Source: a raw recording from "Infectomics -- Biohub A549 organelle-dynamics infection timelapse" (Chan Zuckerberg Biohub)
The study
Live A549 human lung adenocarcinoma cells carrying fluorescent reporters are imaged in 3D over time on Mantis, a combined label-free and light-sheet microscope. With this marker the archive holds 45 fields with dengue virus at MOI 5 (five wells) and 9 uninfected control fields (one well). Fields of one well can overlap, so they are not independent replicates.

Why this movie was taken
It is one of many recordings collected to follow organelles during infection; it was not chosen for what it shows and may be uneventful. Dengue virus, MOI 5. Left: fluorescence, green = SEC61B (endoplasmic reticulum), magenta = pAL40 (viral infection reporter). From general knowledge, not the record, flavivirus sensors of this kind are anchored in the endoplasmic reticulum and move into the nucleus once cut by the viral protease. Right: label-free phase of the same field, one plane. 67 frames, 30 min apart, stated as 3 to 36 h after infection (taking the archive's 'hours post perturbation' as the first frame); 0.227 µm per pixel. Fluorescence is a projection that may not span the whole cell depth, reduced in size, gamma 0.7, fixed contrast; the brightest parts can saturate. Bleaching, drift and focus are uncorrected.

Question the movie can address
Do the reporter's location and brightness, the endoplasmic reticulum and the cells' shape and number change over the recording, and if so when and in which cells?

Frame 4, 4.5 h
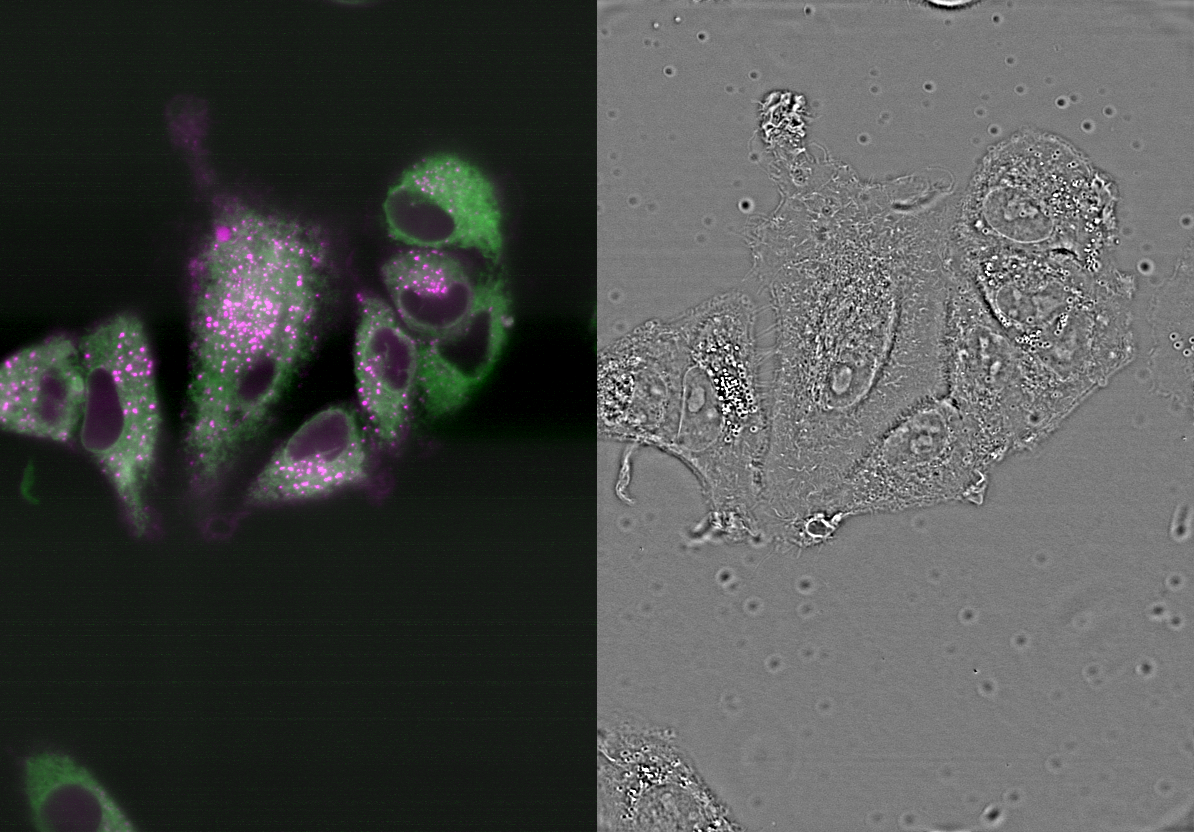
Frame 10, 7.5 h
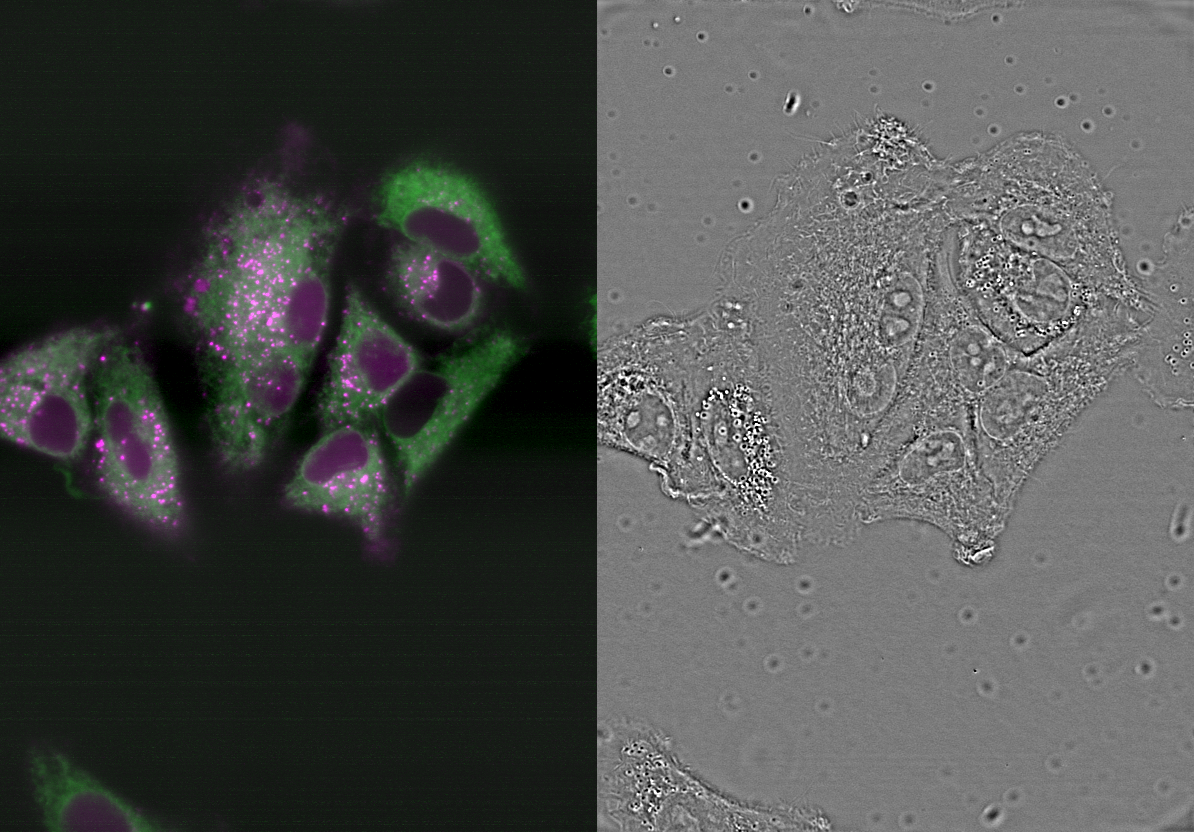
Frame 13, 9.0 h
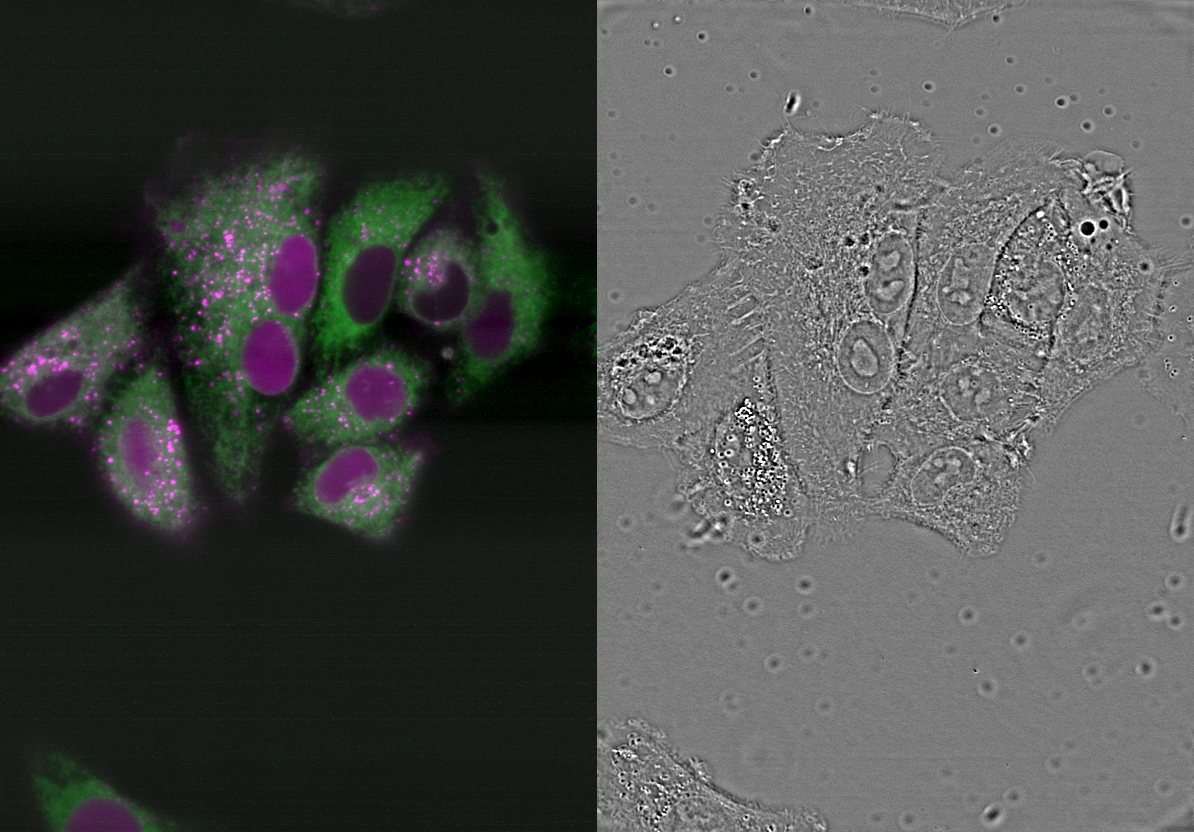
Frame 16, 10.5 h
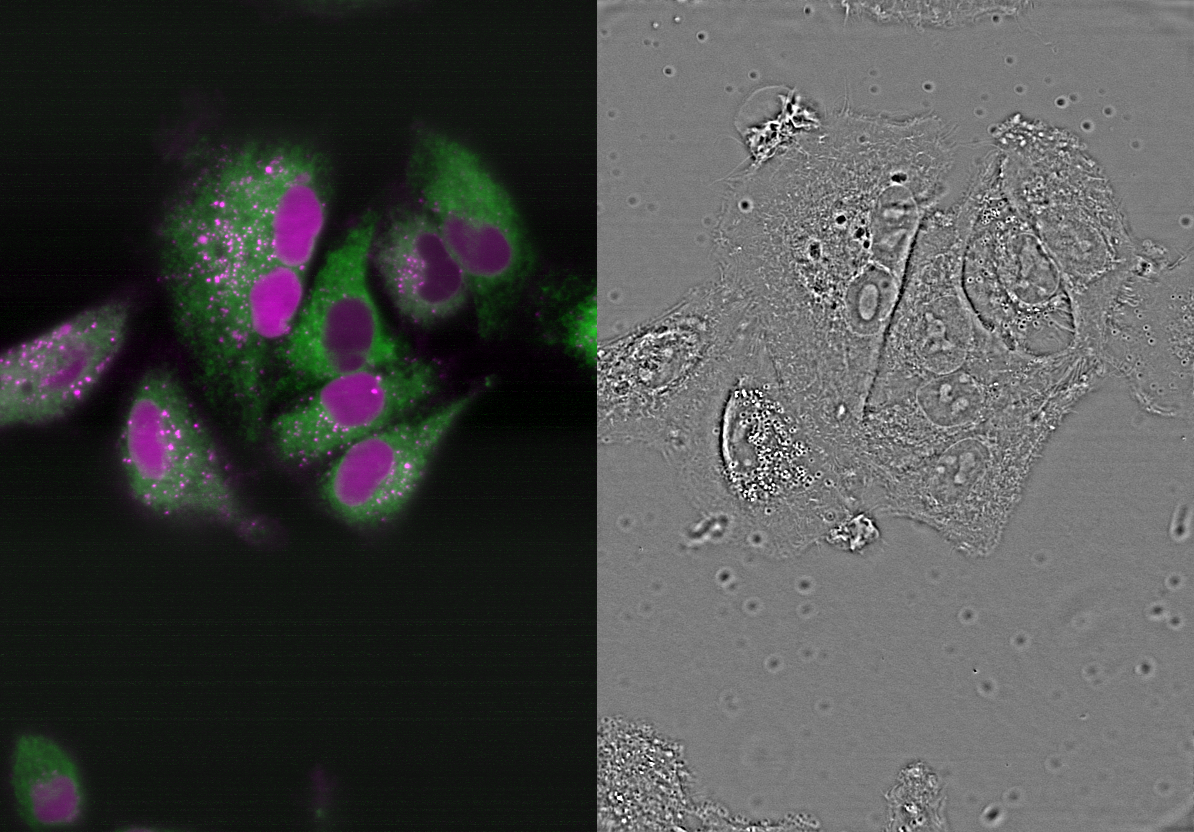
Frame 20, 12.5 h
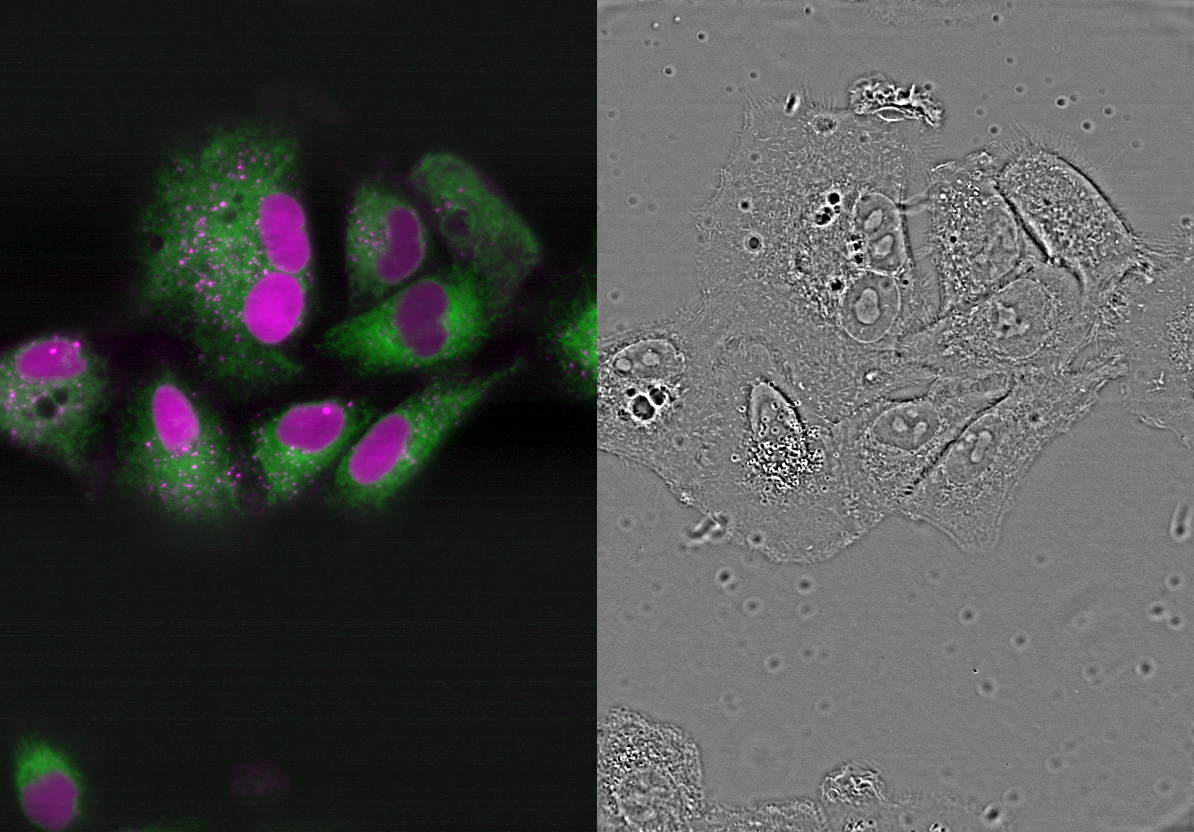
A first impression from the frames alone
The same cell gathers its thick centre into a sharply bounded dome twice, and its nuclei drop out of the reporter image both times. Seen: around 5.5-6.5 h the phase image shows a sharply outlined oval in the cell's middle. SEC61B narrows and the nuclei are not distinguishable in fluorescence. By 7.5 h the cell has opened out and two nuclei are visible. From about 15.5 to 19.5 h a similar bounded oval returns, the nuclei dim or vanish, and it relaxes by about 20.5 h while thin lamella stays spread throughout. The notes treat the first episode as nuclei hidden under puncta and the second as possible stress. Read together, they suggest a recurrent, reversible contraction of the central cytoplasm over a still-attached lamella (inference). The first episode precedes any clear reporter response, so late infection stress is not needed to explain it. It also makes this cell's onset uncertain, because its nuclei were hidden just before they appeared bright.

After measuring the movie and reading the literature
Big cell's middle bunches up twice, hiding nuclei
One very large two-nucleus lung cell twice showed a sharply edged mound-like outline around its central cytoplasm that later disappeared; its nuclei dimmed or vanished meanwhile, most likely because they left the imaged layer rather than because they lost the infection reporter, but cell height was not measured.

The tests that would settle this, cell height and nuclear depth from z-stacks and a myosin test, could not be run. What follows rests on one cell, seen in a fluorescence projection and one phase plane.

The largest cell in this dengue-exposed field has two nuclei and a broad thin skirt. Twice its granular centre acquires a sharp oval edge in phase and then loses it: about 5-6.5 h and 15.5-19.5 h. The skirt stays spread. Neighbouring nuclei stay sharp, and image quality shows no step at either onset.

Several details need correcting. In the first episode only one nucleus was visible even at the first frame, so hiding of the other began before filming. In the second, only the upper nucleus vanishes; the lower one shrinks and dims, partly out of step with it. The upper nucleus shrinks once more around 25.5-29 h without an oval, so two of three dips coincide with one. Only the second episode contains large vacuoles.

Nuclear dropout is best explained by depth. Where the tracker still found the upper nucleus, reporter fell from 0.53 to 0.27 while ER rose from 0.05 to 0.16; by 20 h these were 0.78 and 0.02. It went undetected in four frames between. Cytoplasmic reporter did not rise, which argues against leakage, although total signal was not measured. The projection may not span the cell and could by itself produce the apparent loss of nuclei. It could not produce the phase oval, but a single phase plane cannot prove a dome.

Four large cells with two apparent nuclei were followed in other movies. None showed the oval. One, uninfected, hid one nucleus under ER for a single frame and later largely covered both. So nuclear dropout needs neither infection nor an oval. The oval's own cause is open: 0 of 2 followed control cells showed it, and virus was present throughout in this well.

Contraction is plausible but unproven. Central ER did not concentrate in the second episode, and the small rise in the first may only reflect a nuclear void filling in. Repositioning during migration, with vacuoles helping later, is a serious rival.

The caution about reporter onset is fair but modest: at 8.5 h, once visible, the two nuclei had reporter-minus-ER of 0.19-0.23 against 0.20 in one continuously visible neighbour.

No paper accompanies the record. The only paper opened, PMC9640912, describes the reporter type; the passages read mention no such event. The useful lesson is practical: a fall in projected nuclear reporter can be geometry, and ER signal at the nuclear site flags it. The finding is minor.

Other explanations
1. Nuclear repositioning during migration or lamella spreading, without contraction (about 35%; compatible with nuclei leaving the captured layer). For: the cell translocates and its nuclei reorient throughout; control dropout without oval; extra dip without oval. Against: the oval coincides with two of three dips.
2. Vacuoles displace the nuclei in episode 2 (about 15% as main cause). For: vacuoles cluster inside the oval and one indents the upper nucleus at frame 24. Against: none in episode 1; vacuoles persist after recovery; an uninfected binucleate cell keeps both nuclei visible beside a large vacuole.
3. Envelope leakage or reporter loss in episode 2 (about 7%). Against: non-nuclear red falls, 0.079 (frame 24), 0.046 (28), 0.037 (32); green fills the site; red returns to 0.78. Limit: the projection could also hide leaked signal, and the total was not measured. Upper-nucleus red was already slipping before the oval.
4. Focus or stage drift (about 3%). Against: neighbours sharp, metrics smooth.
5. Puncta covering nuclei in episode 1 (about 5%). Against: the SEC61B void and the phase outline also go.

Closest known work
Only one paper was opened. PMC9640912 (opened, passages around search words only): dual ER / dengue-protease reporter in living cells, nuclear signal from about 8 h and rising. Same: reporter type and similar onset. Differs: the passages read contain nothing on reversible nuclear dropout or central doming. Left as new against it: the reversible oval with nuclear dropout in one giant cell, and the warning that projected nuclear signal can fall for geometric reasons.
PMC5974301 (not opened, abstract opening only): loss of STEF/TIAM2 reduces actin cables above the nucleus and raises nuclear height. Same: nuclear height depends on actomyosin. Differs: genetic depletion, no cycle in one cell.
PMC2705188 (not opened, abstract opening only): RhoA/ROCK/microtubule control of contractility. Differs: no such dome in the text seen.
PMC6199859 (not opened, abstract opening only): flattened, polynucleate giant A549 cells after staurosporine. Same: cell line and form. Differs: drug-induced; no central doming in the text seen.

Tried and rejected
Two upper-nucleus values (frames 26 and 31) were dropped on recheck because the disc positions were guessed where the tracker had lost the nucleus; at frame 26 the faint remnant lies about 20 px away. The 8.0 h upper-nucleus value was dropped because its disc lay near the nuclear edge. Early tracker areas (frames 9-10) include puncta, and the tracker merges neighbouring nuclei in frames 15-21. The central disc uses hand-placed, interpolated centres; its 'nucfrac' column was ignored. A rounded cell at frame 24 as a test of captured depth was not decisive: fluorescence disc about 61 px wide, phase dark ring at radius 38 px. First sanity script failed and was rerun.

